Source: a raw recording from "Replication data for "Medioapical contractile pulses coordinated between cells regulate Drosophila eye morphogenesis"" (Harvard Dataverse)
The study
The authors film the apical surface of the retina in intact, living Drosophila pupae during lattice remodelling, to examine what the actomyosin network in the middle of a cell's apical face (medioapical, as opposed to junctional) does in eye morphogenesis. Each ommatidium has four central cone cells and two primary pigment cells, framed by secondary (edge) and tertiary (corner) lattice cells and bristles.

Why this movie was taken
It is one of several recordings in which a 740 nm two-photon laser was aimed at the medioapical network of one secondary or tertiary lattice cell; here a tertiary one. Wild type apart from the reporters (inferred). Green: Utr-GFP (F-actin); magenta: Sqh-mCherry (myosin II, weak and noisy, smoothed); overlap white. Confocal, single optical plane, 180 frames 1 s apart, 0.085 µm per pixel. The laser acted after the 5th frame (about 4 to 5 s; the paper gives 6 s). The target, inferred from the images, is about 63% from the left and 65% from the top. Exact age is not recorded. Black borders probably come from drift correction; brightness can change with bleaching or focus.

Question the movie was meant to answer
Does targeting the medioapical actomyosin of one lattice cell affect that cell's apical shape or its neighbours, and how do F-actin and myosin II behave afterwards?

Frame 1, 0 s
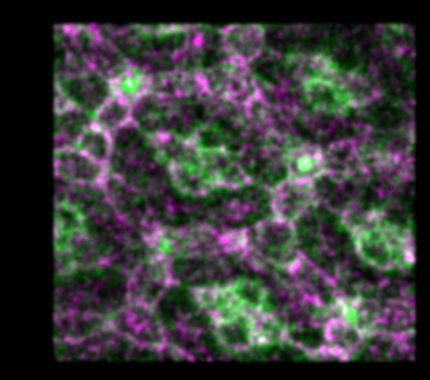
This is the living pupal retina, where contractile cells tile the apical surface into a lattice. At each ommatidium's centre, four cone cells form an F-actin-rich cluster, bright with Utr-GFP. Around them, two broad primary pigment cells appear dim, so they carry little apical F-actin or myosin in this plane. Secondary and tertiary lattice cells and bristle groups fill the narrow spaces between ommatidia; the compact, intense actin foci at several corners are probably bristle cells.

Lattice cells are known to set their apical area through two linked actomyosin pools: a junctional belt and a medioapical meshwork that assembles and disassembles in pulses, pulling the contacts inward. Neighbours share junctions, so each cell's shape reflects a balance of forces. The laser will disrupt the medial pool in one tertiary cell, testing whether it restrains that cell's apex and loads its neighbours.

The tissue is still unperturbed. Near the intended target, a small rounded apex has a rim containing both reporters and a darker, sparsely speckled centre, suggesting a modest medial network at this instant. Sqh-mCherry is concentrated in a short patch and a line just beyond its edge, so myosin is unevenly distributed among the lattice cells. Tension cannot be read from one frame, and the noisy myosin signal makes faint medial structures uncertain.

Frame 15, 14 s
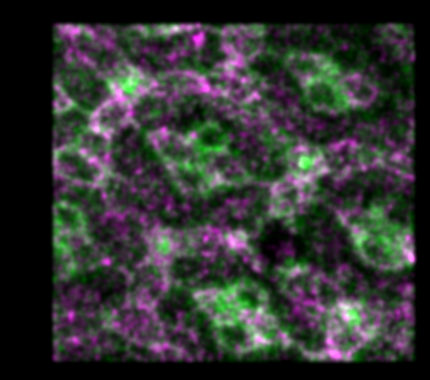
The targeted tertiary cell loses its medial F-actin at once, and its apex begins to relax outward. In the first frame after the laser, Utr-GFP at its centre falls by roughly three quarters; Sqh-mCherry there drops less sharply and keeps declining over about eight seconds. Over the same nine seconds its contacts with the lattice cell on the bristle side and with the secondary cell opposite move apart, from about 4.0 to 5.2 µm, and the rim facing the adjacent primary pigment cell becomes hard to trace.

Instant loss followed by slower separation fits removal of a contractile medial meshwork that had been holding the contacts in, leaving neighbours' tension to pull them apart. Bleaching could explain the sudden darkness but not the moving contacts; with one rim faint, the area gain is uncertain.

A Sqh-mCherry patch remains off-centre, fading to about half, so depletion is uneven. The bristle-side lattice cell keeps its ring, but its near edge has already been pushed back by about 0.6 µm. The adjacent primary pigment cell also dims by about a quarter in both reporters, so stretching or damage may reach across that border. Cone-cell clusters stay intact, and no actin recovery is visible yet.

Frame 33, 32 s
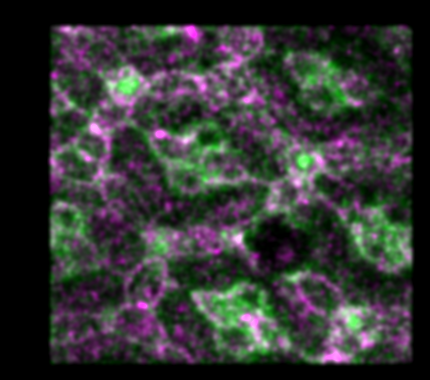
The targeted tertiary cell keeps relaxing, and its apex now looks wider and rounder. Over these 18 seconds its contacts with the bristle-side lattice cell and with the secondary cell opposite each retreat by about 0.5 µm, so their separation grows from about 5.2 to 6.3 µm, at about half the earlier rate. Traced through its visible contacts, the apex has roughly doubled in area since before the laser. Bleaching alone would not move these contacts: with its medial meshwork depleted, the cell probably yields to neighbours still pulling on shared junctions.

The neighbours change too. The bristle-side lattice cell is now about a quarter shorter than before the laser. The secondary cell opposite turns from a myosin-speckled apex into a clear junctional ring with an emptier centre, its Sqh-mCherry falling by about a third in this interval. It may be disassembling its own medial network as tension drops, though stretching, spreading damage or a slight change of focus could contribute.

Utr-GFP has not returned to the target's medial apex. The off-centre Sqh-mCherry patch stays in place while the contacts move away, so it looks like a static remnant more than a network under tension. Myosin brightens at one distant cone-cell contact.

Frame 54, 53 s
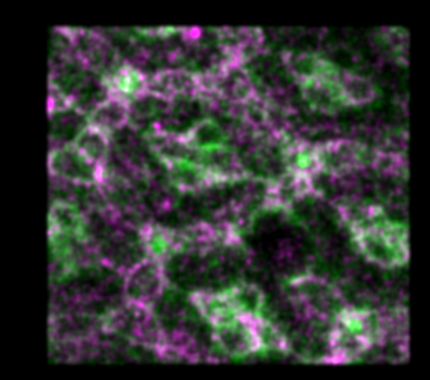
The targeted tertiary cell stays relaxed, but its expansion has slowed markedly. Over these 21 seconds the distance between its bristle-side and opposite contacts grows only from about 6.3 to 6.8 µm, with slightly more of the movement toward the secondary cell opposite than toward the bristle-side lattice cell, which remains compressed. The F-actin-poor area reaches its largest extent, about 18 µm², near 45 to 53 s. The cell is probably approaching a new force balance: with its medial pull weakened, it yields until junctional tension and its neighbours' resistance stop it.

The medial apex shows no clear recovery of Utr-GFP. Faint F-actin along the bristle-side margin could be early cortical reassembly, but it is close to the noise. The off-centre Sqh-mCherry patch persists without moving or condensing into a contractile focus, so it gives no sign of restoring constriction.

The secondary cell opposite stays a hollow ring with little medial myosin. At the target's third lattice neighbour, the long secondary cell with the myosin-rich tip, that contact flickers and ends more diffuse. Cone-cell clusters remain intact; their changing myosin spots and softer outlines probably reflect normal fluctuation plus slight defocus, not a spreading wound response.

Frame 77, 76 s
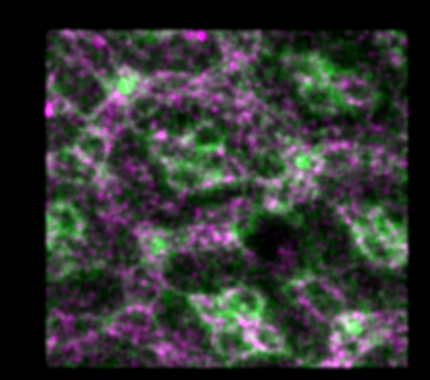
The targeted tertiary cell has reached a near-plateau: over these 23 seconds its bristle-side and opposite contacts separate by only another 0.15 µm, to about 6.9 µm, and it does not constrict. The bristle-side lattice cell holds its narrow, actomyosin-rich edge. This fits the force balance suggested earlier, with junctional tension and neighbours' resistance now probably matching the outward pull.

F-actin begins to reappear around the edge of the depleted apex. The darkest zone shrinks from about 18 to 14 µm² although the contacts do not move in, and a faint Utr-GFP band emerges toward the adjacent primary pigment cell, more than 1 µm outside the old border there. This could be early cortical actin in the target or the pigment cell's own apical actin; I cannot assign it. The off-centre Sqh-mCherry patch persists without focusing, so contractility has not visibly recovered.

The secondary cell opposite regains some apical F-actin but not its medial myosin, so its two networks recover differently. Myosin in the long secondary cell fluctuates without net movement of its contact with the target. Farther away, some lattice-cell rings fade while one cone-cell group becomes clearer, which suggests uneven focus plus ordinary turnover more than spreading damage.

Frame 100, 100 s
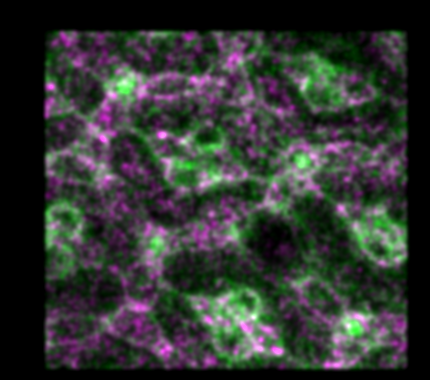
The targeted tertiary cell stays relaxed for another 24 seconds, its contacts holding about 7 µm apart, while F-actin creeps back around its edge. Its F-actin-poor core shrinks by about a fifth, to roughly 11 µm², and ends rounder. Utr-GFP strengthens beside the contact with the long secondary cell, and the faint band toward the adjacent primary pigment cell becomes clearer. The core closes in while the contacts do not, so this looks like cortical reassembly without constriction, although it is too weak to show whether the target or the pigment cell is building the band. The off-centre Sqh-mCherry patch flickers, brighter at 96 s than at 100 s, without gathering into a focus, so no contractile pulse has resumed.

The bristle-side lattice cell briefly gathers myosin at its near edge, brightest around 92 s, and falls back to its earlier level by 100 s, when its ring looks more open. The border does not clearly move, so this is ordinary fluctuation more than a loss. In the neighbouring ommatidium, cone-cell contacts keep their F-actin and one persistent myosin spot, so the mechanical effect still looks local.

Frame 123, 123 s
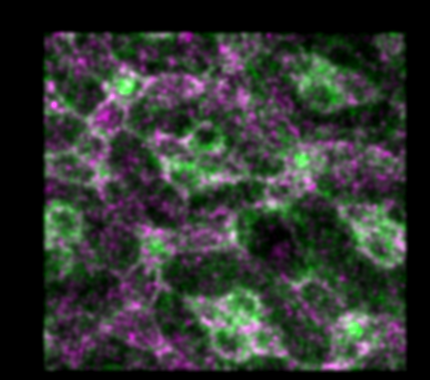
The targeted tertiary cell remains relaxed, and the edge F-actin that had begun to return mostly holds its level. The F-actin-poor core shrinks only slightly further, to about 10.6 µm², with Utr-GFP retained beside the long secondary cell and in the faint band toward the adjacent primary pigment cell. The contact with the long secondary cell sharpens into a short actomyosin-rich line by 123 s without moving inward, so this looks more like cortical reassembly than constriction, though a focal change could contribute. The off-centre Sqh-mCherry patch persists without a matching medial actin network.

Unablated lattice cells show what the target lacks. Near a distant bristle, a small, probably tertiary cell runs a medial myosin pulse: Sqh-mCherry is low near 108 s and rises by about half to a peak around 121 s, while Utr-GFP there hardly changes and its outline does not measurably contract. A pulse of this size is therefore not enough, on its own, to visibly shrink that apex. A myosin spot at a cone-cell contact in that ommatidium holds until 119 s, then fades by 123 s, while the cluster keeps its arrangement.

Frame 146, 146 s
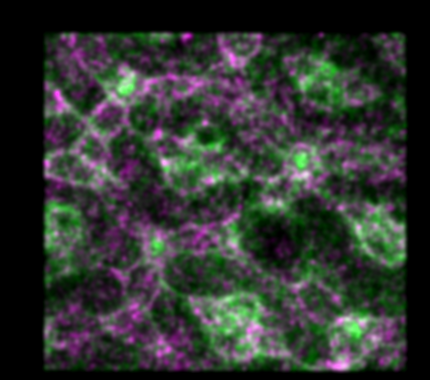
The targeted tertiary cell stays relaxed, and one of its junctional borders now re-forms. From about 130 to 135 s, Utr-GFP and Sqh-mCherry build a line along the contact with the primary pigment cell that lies between the long secondary cell and the secondary cell opposite; by 144 s it is nearly continuous. That pigment cell also gains apical F-actin and myosin, by roughly a third in this interval. The two cells may be reinforcing their shared junction after the stretch, although a local focal change could contribute.

The F-actin-poor core shrinks only slightly and the contacts do not move in. The contact with the long secondary cell ends more diffuse. The off-centre Sqh-mCherry patch persists weakly, still without a matching actin network, so the cell has probably not rebuilt a medial meshwork able to pull on its junctions.

The small unablated cell by the distant bristle shows the contrast: its medial myosin is strong at 123 s and largely dispersed by 128 to 131 s, while its junctional ring remains. This fits the disassembly phase of a medial pulse, although its apex does not measurably widen. The nearby cone-cell myosin spot returns at 127 s, so its loss at 123 s was only a flicker.

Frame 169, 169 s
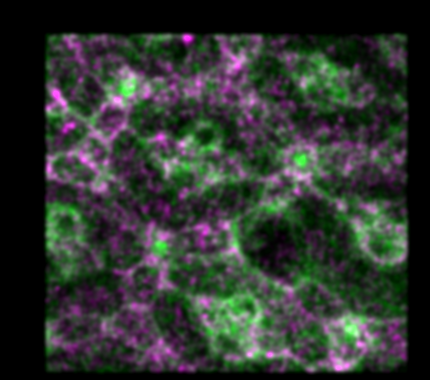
The targeted tertiary cell remains relaxed, but its junctional cortex is now far more continuous than its medial apex. Utr-GFP and Sqh-mCherry strengthen further along the curved border from the long secondary cell, past the primary pigment cell, to the secondary cell opposite. The border shifts slightly outward, by about 0.3 µm, and the F-actin-poor core inside does not shrink, so the junctional belt is probably being reinforced under load without a medial meshwork to pull it inward. The off-centre Sqh-mCherry patch thins and flickers, ending weak and diffuse, which gives no sign of a new contractile focus.

The primary pigment cell on the other side of that border keeps gaining apical F-actin and myosin, faster than other primary cells in view. It may be assembling cortex in response to its neighbour's expansion, though a local change of focus cannot be excluded.

Near the distant bristle, junctional myosin on the contact between the small cell chain and the elongated secondary cell flickers, with a distinct streak at 150 s. Its overall level stays within the range seen there all along and the contact does not clearly shorten, so this is ordinary turnover. Cone-cell clusters keep their arrangement.

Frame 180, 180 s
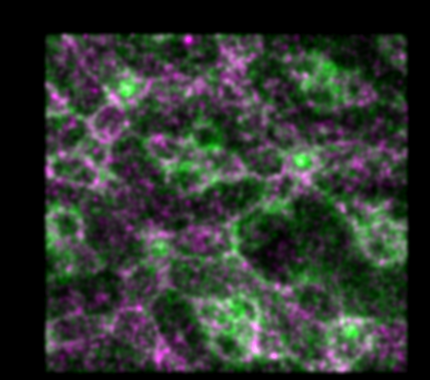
The targeted tertiary cell ends the recording still relaxed, though F-actin is starting to re-enter its apex from the edge. From about 173 s, weak Utr-GFP speckle extends inward from the bristle-side and adjoining margins, leaving the darkest core smaller, about 8 µm², and farther from the bristle by 180 s. The curved junctional border does not follow it inward, so this looks like early cortical reassembly without effective pulling; a small focal change could also contribute. Sqh-mCherry in the core stays faint and diffuse, with no contractile focus.

Near the distant bristle, junctional myosin on the elongated secondary cell's contact keeps flickering, weaker near 173 s and stronger again at 176 to 178 s, without clear shortening.

Over three minutes, the sustained widening, from about 4 to just over 7 µm between opposite contacts, supports a medial network that restrains this cell's apex. Lasting effects are confined to its immediate neighbours but are not small there: the bristle-side lattice cell stays about a quarter shorter, the secondary cell opposite keeps less than half its medial myosin, and the primary pigment cell along the re-formed border has roughly doubled its apical F-actin since about 100 s. Damage beyond the target's medial network cannot be excluded.

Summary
Lattice cells set their apical area by balancing medioapical and junctional actomyosin against the pull of neighbours through shared junctions. At 0 s the targeted tertiary cell has a small, rounded apex with an actomyosin rim and a sparse medial network. After the laser (about 4 to 6 s), medial Utr-GFP drops at once and Sqh-mCherry over about ten seconds. The apex then widens: its bristle-side and opposite contacts lie about 4.0 µm apart before, 5.2 µm at 14 s, 6.3 µm at 32 s, 6.8 µm at 53 s and about 7 µm from 76 s on, probably as junctional tension and neighbours' resistance balance the outward pull. The F-actin-poor core is largest near 50 s, then shrinks from its edge by about 40% by 123 s while the contacts stay out. From about 130 s a curved border with one primary pigment cell re-forms, and by 180 s weak F-actin speckle extends inward. Myosin forms no new medial focus and the apex does not reconstrict. Elsewhere, lattice-cell myosin keeps fluctuating and cone-cell clusters stay intact.

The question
This movie answers it partly. The apex expands after the laser and stays expanded, which supports medioapical actomyosin restraining apical area; bleaching alone would not displace contacts. Cutting the medial-apical cortex also expands the apex in Xenopus epithelium (PMC6424563), and the dataset's other tertiary-cell ablation widens too, more slowly. Neighbours respond locally: the bristle-side lattice cell is about a quarter shorter from 32 s, and the secondary cell opposite yields at its shared end and loses over half its medial myosin. F-actin starts returning from the margins from about 60 to 76 s, while medial myosin remains faint and unfocused. The poorly traceable border with the adjacent primary pigment cell, focal shifts, a single cell and the lack of an off-target control leave the exact area gain, and damage to junctions or membrane, unresolved. In fly embryos a single-cell wound forms an actin ring in about 30 s (PMC9497110); none is seen here, which weakly argues against a large membrane tear.

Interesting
1. F-actin returns along the target's margins and spreads inward without matching medial myosin; myosin returns only at the re-formed border. Assembly may recover before contractility, perhaps from junctional nucleators. The persistent off-centre Sqh-mCherry patch does not move while the contacts do, and a similar patch appears in the other tertiary-cell ablation, so it may be a laser remnant instead of active myosin. Moderate confidence, since bleached Sqh-mCherry could mimic the lack of recovery. Test: longer recordings with a Rho1 activity sensor, a formin or Arp2/3 reporter and a bleach-only control.

2. The target's border with the adjacent primary pigment cell fades after the laser. A faint F-actin band then lies over 1 µm farther out (clearest at about 76 to 140 s), and by 180 s the two apices look almost continuous. That pigment cell also loses about half its myosin signal by 53 s. The junction may be thinned, damaged or out of plane. Low confidence. Test: an E-cadherin or membrane marker in z-stacks, with a dye to check membrane integrity.

3. Neighbours respond in opposite ways. The secondary cell opposite loses medial myosin within half a minute, whereas the primary pigment cell along the re-formed border roughly doubles its apical F-actin and myosin between about 100 and 180 s. Cells may tune their medial networks to the changed load, but at different speeds. Low to moderate confidence, since a local focal change could contribute. Test: z-stacks with a Rho1 activity sensor in all immediate neighbours, compared with the same cell types around unablated cells.

